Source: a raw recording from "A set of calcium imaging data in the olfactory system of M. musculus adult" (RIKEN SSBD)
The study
In vivo two-photon GCaMP imaging in adult mice of sensory neuron cell bodies, their axon terminals in glomeruli, and mitral/tufted cells, comparing activity during nasal airflow and during odors at several dilutions.

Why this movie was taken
It is one trial of many, made to compare airflow and odor activity; narrow strips were scanned at about 28 Hz to follow single sniff cycles. It shows olfactory bulb glomeruli (mitral/tufted cell dendrites, inferred; GCaMP variant not recorded). Odor: benzaldehyde 1:2000, inferred from the label 'bz2000'. Artificial sniffing, one cycle per 0.6 s (inferred). No stimulus or breathing trace exists; odor onset near 43 s is only inferred from signal timing in sampled trials of the series, and offset is unknown. Both panels show the same 509 x 24 µm strip, 0.66 µm per displayed pixel. Top: smoothed gray fluorescence, fixed contrast. Bottom: dF/F against the mean of 36-41 s, 4 µm blur: black no change, red +30%, yellow +80%, white +150% or more, blue -25%, cyan -50%. 264 frames, each the mean of 3 scans, 0.106 s apart, cover 36.0-63.9 s of a 70 s recording. Motion, bleaching and detector offset are uncorrected, so shifts or drift can appear as dF/F changes.

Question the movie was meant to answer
Does fluorescence in this strip change during the trial, and if so where, when, and with any relation to the sniff cycle or presumed odor period?

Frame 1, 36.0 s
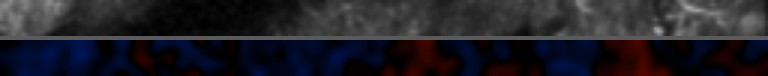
This strip crosses the glomerular layer of the mouse olfactory bulb, where the axons of sensory neurons sharing one odorant receptor converge on a glomerulus and release glutamate onto the apical dendrites of mitral and tufted cells. GCaMP, inferred to be in those dendrites, brightens as calcium enters during synaptic drive and firing. Periglomerular and short-axon cells shape this drive, and can also suppress it. From other work, many sensory neurons respond to airflow pressure as well as to odorants, so each artificial sniff can pace the bulb even in clean air. The trial asks how dilute benzaldehyde, presumed to arrive near 43 s, alters that airflow-driven activity.

The dendrites now appear to be at baseline. Labelled neuropil is bright at one end, beside a dark gap that is probably a vessel or poorly labelled tissue; toward the other end, thin bright processes, probably dendrites, lie near a rounded profile that may be a cell body. Calcium signal departs only weakly from the reference, in small patches above and below it, with no whole glomerulus clearly active. These patches could be sniff-linked fluctuation, noise or slight tissue movement; one frame cannot tell, nor place this moment within a sniff cycle.

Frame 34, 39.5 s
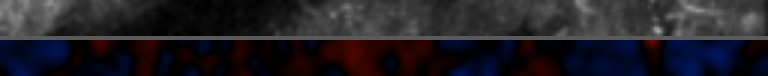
The bulb is in its pre-odor state, and its mitral/tufted dendrites already pulse with the presumed sniff. Calcium at the bright end crests every 0.6 s, from 36.3 to 39.3 s, swinging by about 13% of baseline. The fine dendrites beat at the same interval by about 11%, but crest roughly 0.2 s before the bright end. Neuropil around the bright process beats more weakly, by about 6%, and the central neuropil hardly at all. No territory shows a lasting change.

Airflow is the likely pacemaker: even without odor, moving air drives sensory neurons in time with the sniff, partly by mechanosensation [PMC7378796]. Different crest times suggest that separate glomeruli receive or process this drive at different sniff phases.

Tissue movement is an unlikely main cause. A bright spot about 10 µm from the fine dendrites and the rounded profile beside them hardly beat, whereas the signal follows the whole dendritic tree. The link to airflow remains inferred, because no breathing trace exists.

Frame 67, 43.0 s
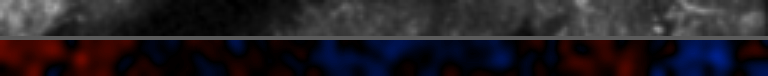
The bulb keeps its airflow-paced rhythm until the presumed odor onset, still without a sustained response. The bright end crests every 0.6 s through 42.4 s, at no more than about 12% above baseline, and is rising again at 42.9-43.0 s. The fine dendrites also keep beating, rising to about 6% above baseline at 42.7 s before returning to their usual trough at 43.0 s, so they are not yet persistently suppressed. Central neuropil stays within a few percent of its mean.

One sniff stands out. At about 42.3 s the neuropil around the bright process, some 50 µm wide, rises to about 13% on average and 20% or more locally, roughly three times its usual crest, then subsides by 42.6 s. It coincides with an ordinary beat at the bright end, so a stronger airflow-driven or spontaneous burst in that glomerulus could explain it. It comes about 0.7 s before the inferred onset, which is too uncertain to exclude early odor. A single event cannot decide.

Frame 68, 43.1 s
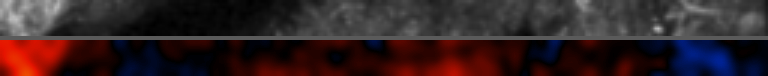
The mitral/tufted dendrites at the bright end take up calcium abruptly: within about 0.1 s their GCaMP signal climbs from about 7% to nearly 30% above baseline. This fills the labelled neuropil up to its slanting border with the dark gap, as expected if one glomerulus received a synchronous volley of sensory input. Central neuropil also turns from slightly below its mean to 4-9% above it, and locally to about 20%, so input probably reached a second territory too.

The rise starts on an airflow beat that was already under way, but the beats before it never exceeded about 12%. An ordinary airflow-driven sniff is therefore too weak to explain it, and odor arriving on this inhalation fits better, as does the timing of the presumed onset. One exceptional sniff cannot yet be excluded, so persistence over later cycles will matter.

The fine dendrites lie about 9% below reference, which is the normal trough of their own beat. Bright features hold their place, which argues against sideways slippage; a focus shift remains possible.

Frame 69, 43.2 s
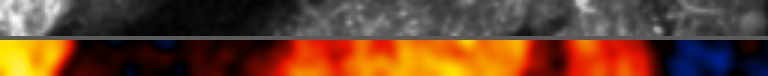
Glomerular input is now driving mitral/tufted dendrites across much of the strip. Calcium at the bright end nearly triples its rise within 0.1 s, to about 80% above baseline, while central neuropil climbs to about 45-60%, and 75% locally, over some 160 µm. Mouse glomeruli are typically 50-100 µm across, so the central zone probably spans more than one.

A third territory, about 55 µm wide around the bright process, jumps from near baseline to about 35%. It joins roughly one time step, 0.1 s, after the other two, perhaps through slower sensory input or recruitment, though a small early rise could be hidden in noise.

The dark gap stays near baseline, and a narrow band between the central and third territories has only begun to rise, by about 10%. Such sharp borders, with bright features still in place, make a focus shift an unlikely main cause. The fine dendrites sit about 8% below reference, still within the trough of their airflow beat, so it is too early to say whether odor suppresses them. The size far exceeds the airflow beats and favors odor, but only later cycles can show whether it persists.

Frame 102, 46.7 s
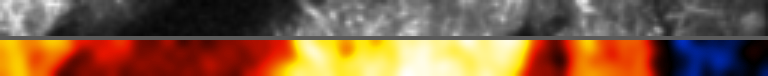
The dendrites have moved into a sustained, sniff-paced response lasting over 3 s, which favors odor over one strong sniff. The bright end crests every 0.6 s from 43.4 s, reaching about 130% above baseline at 44.0 s and 103% at 46.4 s, with troughs falling from about 97% to 60%. Its crests come about 0.2 s earlier in the cycle than the airflow beats did, so odor changes the timing as well as the size of its drive. Central neuropil beats in step on a plateau that passes the measurable 150%.

The territories then diverge. The third territory overtakes the bright end, at about 140% by 44.0 s, then falls to 50-65%. The narrow band beside it flares to about 80% at 43.6 s and is below 20% by 44.6 s while its neighbours stay near maximum, so this is a separate onset response, perhaps of juxtaglomerular cells or rapidly adapting dendrites. Dim tissue beside the bright end peaks near 65% and drops to about 25%. Receptor adaptation or presynaptic inhibition could explain such losses; the dark gap's rise may be scattered light.

The fine dendrites stop beating. Their swing shrinks from about 11% to 1% and their calcium stays about 6-14% below reference, as expected if odor removes or inhibits their airflow drive.

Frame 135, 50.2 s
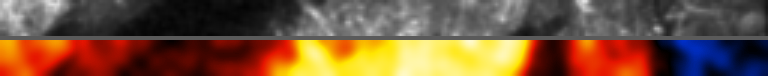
The mitral/tufted dendrites remain in their odor-like response, about 7 s after the presumed onset, with one calcium transient per presumed sniff. The bright end swings by about 40%; its crests decline from about 99% to 81% above baseline and its troughs from about 60% to 40%. The central zone beats in step, falling to about 80-120% between sniffs and returning to roughly 120-150%, where the measurable range ends. Each inhalation therefore renews the drive, and clearance removes part of the calcium before the next.

The third territory beats too, cresting about 0.1 s after the bright end, while its crests slip from about 60% to 38%. Adaptation of sensory neurons or presynaptic inhibition probably trims it faster than its neighbours; bleaching is less likely, because the losses differ so much between territories.

Within the central zone, a patch about 10 µm across reaches only about 50-65%. It may contain a less responsive process or cell body, or bright static label that dilutes the fractional change.

The fine dendrites stay about 10-14% below reference with almost no beat, consistent with continuing suppression of their airflow drive. The rounded profile slips slightly, so a small drift may add to this.

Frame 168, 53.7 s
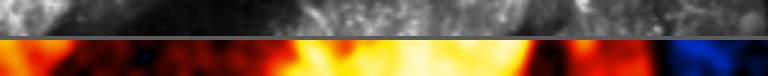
The mitral/tufted dendrites hold their odor-like response beyond 10 s after the presumed onset, still pulsing with every presumed sniff. Bright-end calcium swings between about 30-40% and 70-80% above baseline; central calcium swings from about 70-100% to 105-143%. The slow decline continues but is gentler, with crests losing roughly a tenth over this stretch. Continuing sensory drive is probably approaching balance with adaptation, local inhibition and calcium clearance, at a different level for each territory.

The third territory beats between about 15-20% and 27-34%, cresting roughly 0.1 s after the bright end. That repeated lag suggests slower sensory input or later recruitment in its glomerulus rather than a chance difference in one sniff. The high level reached by the other two at about 51.8 s is an ordinary crest, not an added burst of drive.

The fine dendrites remain about 10-14% below reference and nearly without rhythm. A focus shift alone would not readily erase their beat, so odor-driven suppression of airflow input is the better reading, through lateral inhibition or at the receptor.

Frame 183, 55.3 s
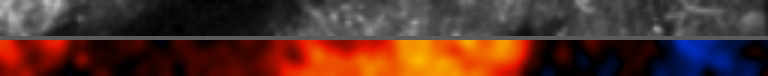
The mitral/tufted dendrites receive their last two strong sniff-paced volleys, then lose much of their odor-like response. Central calcium crests at about 100-130% above baseline at 54.1 s, falls to about 65-80% at 54.5 s and recovers to 100-127% by 54.8 s; the bright end swings with it, between about 24% and 60-66%. These beats extend the 0.6 s rhythm that has run since onset.

The third territory is low at 54.0 s, when its neighbours are high, and crests at about 54.2-54.3 s, keeping its lag of roughly 0.1 s.

After 54.8 s the next rise nearly fails. Only a small one, about 5%, appears at the bright end near 55.2 s, while central calcium keeps falling to about 40-50% and the third territory reaches baseline by 55.3 s. Odor has probably ended after about 12 s, leaving calcium to clear, although its offset is not recorded. The fine dendrites stay about 10% below reference with no clear beat, so their suppression has not yet lifted.

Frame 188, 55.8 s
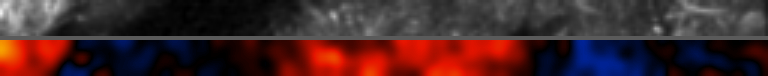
The glomerular territories part ways as the odor-like response winds down. Mitral/tufted dendrites at the bright end fall to about 10% above baseline by 55.5 s, then climb within 0.3 s to about 30%, and to nearly 60% at the strip's edge. So fast a rise needs new calcium entry, and it comes about 0.6 s after the faint crest at 55.2 s, so a fresh sniff-paced volley probably arrives. Airflow or lingering odor could drive it; in other work, small transients just after odor offset were attributed to odorant not yet cleared from the nose [PMC6597857].

Central calcium pauses near 25-33% at about 55.6-55.7 s before falling again, as if a weak volley on the same sniff briefly offset clearance.

The third territory sinks below reference, to about -10%, as its odor drive ends. Post-odor suppression or lost airflow drive could do this. The dark gap's earlier rise vanishes as its neighbours dim, supporting scattered or out-of-focus light.

The fine dendrites, held low throughout the odor period, climb from about -14% to -2% in the last 0.2 s. Suppression may be lifting, but one rise cannot show it.

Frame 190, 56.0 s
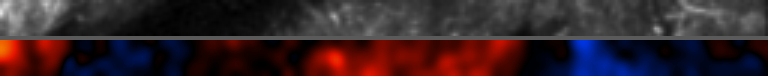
The mitral/tufted dendrites clear calcium between sniffs. Central calcium falls from about 23% above baseline to about 15% within 0.2 s, and the bright end subsides from about 32% to 19%, its extreme edge from nearly 60% to 46%. They drop together, as expected when a short shared sensory input stops.

Clearance is uneven: the middle of the central zone dims most, while a patch about 15 µm across near a bright spot keeps more calcium, up to about 35%. Dendrites there may have higher residual input or slower calcium removal.

The fine dendrites crest slightly above reference at 55.9 s and begin to fall, about 0.1 s after the bright end. This could be their airflow beat returning as odor leaves, but one crest is not yet a rhythm.

The third territory stays about 10% below reference on average, and more along the bright process. The neighbouring narrow band remains near baseline, so uniform bleaching would not explain the loss; post-odor suppression or a local focus change still could.

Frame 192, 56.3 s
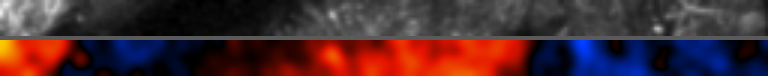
A new sensory volley probably reaches both the bright-end glomerulus and the central territory, interrupting calcium clearance in their mitral/tufted dendrites. Between 56.0 and 56.3 s central calcium climbs from about 15% to 25-30% above baseline, and the bright end from about 19% to 38%, with about 65% at its extreme edge. Such fast rises need fresh calcium entry, and they come about 0.6 s after the previous rise, continuing the sniff pace. The drive is much smaller than during the presumed odor period but larger than the airflow beats before it, so lingering odor is likely to contribute.

The patch near the bright spot gains no more than its surroundings and stands out less, so its slower clearance does not mark it as more responsive.

The third territory does not join, remaining about 10-12% below reference and lower along the bright process. Before odor it shared the airflow beat weakly, so suppression or adaptation of its input would fit.

The fine dendrites dip to about -9%, after their small crest at 55.9 s. They dip as the bright end rises, but whether this is a regular beat is not yet clear.

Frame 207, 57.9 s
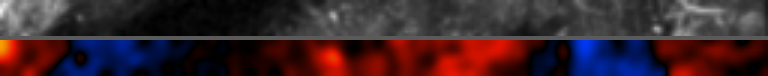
The mitral/tufted dendrites pulse with each presumed sniff on a reduced level of calcium. Central calcium crests at about 28-38% above baseline at 56.4 s, 34-43% at 57.0 s and 29-37% at 57.4 s, sinking to about 15-18% by 57.9 s. The bright end follows the same order, cresting near 47%, with almost 80% at its extreme edge. Crests 0.5-0.6 s apart fit sniff pacing. Pre-odor sniffs are already in the reference, so this extra calcium suggests lingering odor, heightened airflow drive or uncleared calcium.

The fine dendrites have regained their beat. They crest at 56.6, 57.1 and 57.7 s, each time higher, reaching about 16%, and dip between crests to about reference. The adjacent bright spot does not beat, so the dendrites themselves probably change. This suggests airflow drive returning after odor-period suppression, with a swing now larger than before odor. They crest about 0.2 s after the bright end; before odor they crested about 0.2 s before it. Their own timing is unchanged, so the bright end's timing has shifted.

The third territory stays about 13% below reference and has almost no beat, as lasting suppression or adaptation would produce.

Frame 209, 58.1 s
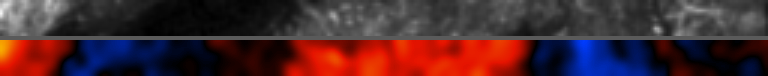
A new sensory volley is probably driving the central mitral/tufted dendrites, right after the last trough. Their calcium rises from about 14-18% above baseline to about 30% by 58.1 s, in two steps of 0.1 s. Such a quick climb needs fresh entry, and it arrives about 0.6 s after the previous crest, adding another beat to the sniff-paced series. The rise spans much the same 160 µm as the odor response, so the same glomeruli probably still receive input from airflow or lingering odor.

The bright end gains with it, from about 19% to 30%, while the third territory stays about 12% below reference beyond an unchanged border, showing that the volley is still selective.

The fine dendrites fall from about 11% above reference to near it. This is the trough of their own beat, which again comes while the bright end rises, so it does not signal a loss of their recovery. Their airflow drive and that of the bright end simply peak at different times in the cycle.

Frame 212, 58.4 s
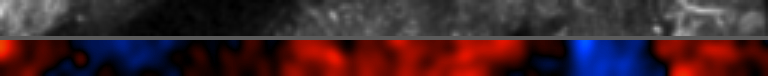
The mitral/tufted dendrites finish this sniff-paced volley and return to calcium clearance. Calcium in the central zone and bright end holds until about 58.2 s, then falls: central neuropil goes from about 30% above baseline to about 17% by 58.4 s, the bright end from about 30% to 12%, and its extreme edge from about 60% to 33%. They fall together within about 0.2 s, as expected if a shared sensory input stops and pumps and buffers lower calcium.

The fine dendrites climb meanwhile, from near reference to about 18% above it, making their next beat. Each crest is a little higher than the last, so their drive is still recovering or rebounding from the odor period. The signal follows the dendritic branches while the bright spot beside them holds steady, which favors calcium over focus movement. Later-phase airflow drive explains the alternation; inhibition by the neighbours' volley is possible, but was not needed for a similar beat before odor.

The third territory stays about 13-15% below reference, still without a beat.

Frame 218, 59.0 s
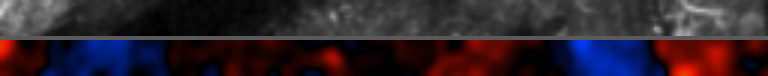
Another sniff-paced volley reaches the bright-end and central mitral/tufted dendrites, but it is weaker than the last. The bright end falls to about 5% above baseline at 58.5 s, crests near 23% at 58.7 s and drops to about 8% by 59.0 s. Central calcium rises only to about 15-17% on the same beat, then sinks to about 3-7%. The crest comes about 0.6 s after the previous one, and its smaller size suggests that residual odor drive is fading, though single sniffs vary.

The fine dendrites dip to near reference at 58.6-58.7 s, then crest at about 21% by 58.9 s, one cycle after their last crest and about 0.2 s after the bright end. This steady lag fits airflow drive that peaks later in the sniff. Brief inhibition could shape the dip, while rhythmic focus movement is unlikely because the bright spot about 10 µm away does not beat.

The third territory stays about 15% below reference, and more along the bright process.

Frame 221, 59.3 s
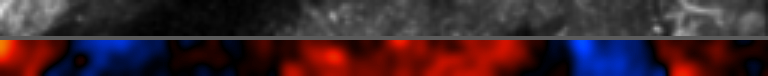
The bright-end and central mitral/tufted dendrites take up calcium again as the next sniff-paced volley arrives. Central calcium rises from about 5% above baseline to about 15-18% by 59.3 s, and locally to 25-35%. The bright end first sinks to about 2% at 59.1 s, then climbs to about 20%, with 46% at its extreme edge. This comes about 0.6 s after the last crest. The bright end's crests have now stepped down from about 48% through 30% and 23% to 20%, as expected if residual odor drive is fading, while the central crest merely equals the last one.

The fine dendrites drop from about 18% to near reference at 59.2 s, then start to recover, again dipping as their neighbours begin to rise. Late-phase airflow drive explains this timing, and brief inhibition early in the sniff could sharpen it.

The third territory stays about 13-15% below reference without a beat.

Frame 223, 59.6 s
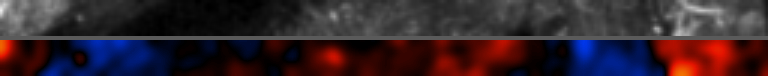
The bright-end and central mitral/tufted dendrites end another brief volley and return to clearing calcium. Central calcium falls from about 15-18% above baseline to 7-10% by 59.6 s, reaching baseline in places. The bright end declines from about 20% to 9%, though its extreme edge keeps about 40%. Both drop within about 0.2 s, as expected when a short sensory input stops.

The fine dendrites rise meanwhile, reaching about 24% above reference on average and nearly 40% in the lower branches, their strongest level so far. They again crest about 0.2 s after their neighbours. Their airflow drive is now well above its pre-odor strength, which would suit rebound after suppression, or a gain in excitability, in a glomerulus that the odor did not excite. Nearby neuropil toward the rounded profile brightens slightly with them, but the bright spot does not, so a focus change can be only a small part of this.

The third territory stays about 11-15% below reference, joining neither phase.

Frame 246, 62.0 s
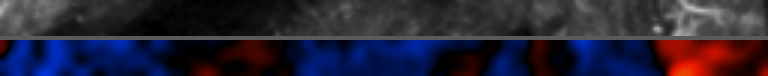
The central and bright-end mitral/tufted dendrites lose their remaining elevated calcium as sniff-paced drive fades and clearance catches up. The central zone shows no clear volley in this stretch and sinks from about 7-10% above baseline to about 5-9% below it by 62.0 s. The bright end still beats at 60.0, 60.5 and 61.1 s, but its crests shrink from about 13% to 5%, and it ends about 10% below reference. Such stepwise fading suits odorant leaving the nose. Undershoot could reflect afterhyperpolarization, inhibition or adaptation; slow drift remains possible.

Beside the bright spot in the central zone, one patch stays elevated until about 60.8 s, then fades along with the spot itself. Slow local clearance or a focus shift could explain it.

The fine dendrites behave oppositely: they crest every 0.6 s, at 59.6, 60.2, 60.7, 61.2 and 61.9 s, at about 21-26%, and never fall below reference. Their rhythm thus outlasts the other dendrites' beat, as airflow drive without odor would allow. Because their immobile neighbour, the small bright spot, stays steady, focus movement is unlikely to create it.

The third territory stays about 8-12% below reference without a beat.

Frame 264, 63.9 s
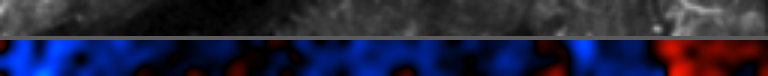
The mitral/tufted dendrites that carried the odor-like response stay quiet: no strong volley reaches the bright end or central zone. The bright end keeps at most a weak beat of a few percent while slipping from about -10% to -17%, and central neuropil settles at about -7 to -10%. The third territory remains about 10% below reference. Inhibition, afterhyperpolarization or adaptation could lower them. Uniform bleaching is unlikely, because the narrow band beside the third territory stays at reference and the rounded profile lies slightly above it. The tissue has shifted by about 0.4 µm, though, so drift may deepen the bright end's loss.

The fine dendrites keep their beat, cresting at 62.5, 63.1 and 63.8 s at about 16-20%, with troughs at 62.3, 62.8 and 63.5 s just above reference. The crests are 0.6-0.7 s apart, so their sniff pacing still holds.

The movie thus best supports two opposite responses on one airflow rhythm: selective, sustained excitation of three territories, and loss of the airflow beat in the fine dendrites, which returns enlarged after the presumed odor period.

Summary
Sensory axons converge on glomeruli and release glutamate onto mitral/tufted dendrites (inferred label), where calcium entry brightens GCaMP and local interneurons can restrain the drive. Before 43.0 s the bright end and the fine dendrites already pulse every 0.6 s, by about 11-13%, as expected of airflow-driven input. At 43.1 s calcium rises steeply in the bright end and begins to rise in the central zone, and by 43.2 s it rises around the bright process. The central zone passes 150% above baseline. All three then pulse with every presumed sniff until 54.8 s while their levels decline, the third territory fastest. A narrow band beside it responds only for about the first second. Over the same period the fine dendrites lose their beat and stay about 10% low. The response collapses by 55.3 s, probably because odor ended. Shrinking beats continue in the central zone until 59.3 s and in the bright end until about 61 s, while the third territory stays low and silent. The fine dendrites regain a larger beat from 55.9 s and keep it to the end.

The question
Yes, with limits. Fluorescence rises selectively in about 160 µm of central neuropil, the bright end and about 55 µm around the bright process from 43.1-43.2 s, and stays high until about 54.8 s. This fits the presumed odor period, but that onset was itself inferred from such signals, and there is no stimulus record or clean-air control. A 0.6 s rhythm is present before, during and after this period. At the bright end it grows from about 13% to 40% of baseline, and its crests move about 0.2 s earlier in the cycle. The period matches the presumed artificial sniff, though no breathing trace proves the link. The fine dendrites show the reverse, an 11% beat that nearly vanishes during the response. Movement is an unlikely cause of their beat, since a bright spot about 10 µm away stays steady.

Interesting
1. The fine dendrites' airflow beat stops as the odor response starts, returns about 12 s later and grows to about 17-18%. Odor may suppress airflow drive through lateral inhibition or at the receptor, with rebound afterwards. The pattern is clear, the cause is not, and this is one trial. In other work, suppression of mitral/tufted calcium usually came with reduced glutamate input [PMC8059884]. Test with blank trials, glutamate or axon-terminal imaging, and interneuron silencing.

2. Excited territories differ in timing. The third joins about 0.1 s late at onset, crests about 0.1 s late during later sniffs, and fades fastest. The bright end's crest shifts relative to the fine dendrites: it follows them by about 0.2 s before odor and precedes them by a similar time afterwards. Glomeruli may differ in receptor affinity, adaptation or inhibition. Confidence is fair, limited by 0.1 s sampling. Test with a concentration series, a recorded sniff phase and GABA-B blockade.

3. After 55.4 s the third territory falls about 10-15% below reference and loses its weak airflow beat. Its step at odor offset, with an unchanged band beside it, speaks against uniform bleaching, but small tissue drift remains possible. In other work, prolonged odor reduced later glomerular responses mainly through adaptation in the periphery [PMC4585128]. Test with repeated trials, blank trials and a calcium-insensitive red marker.

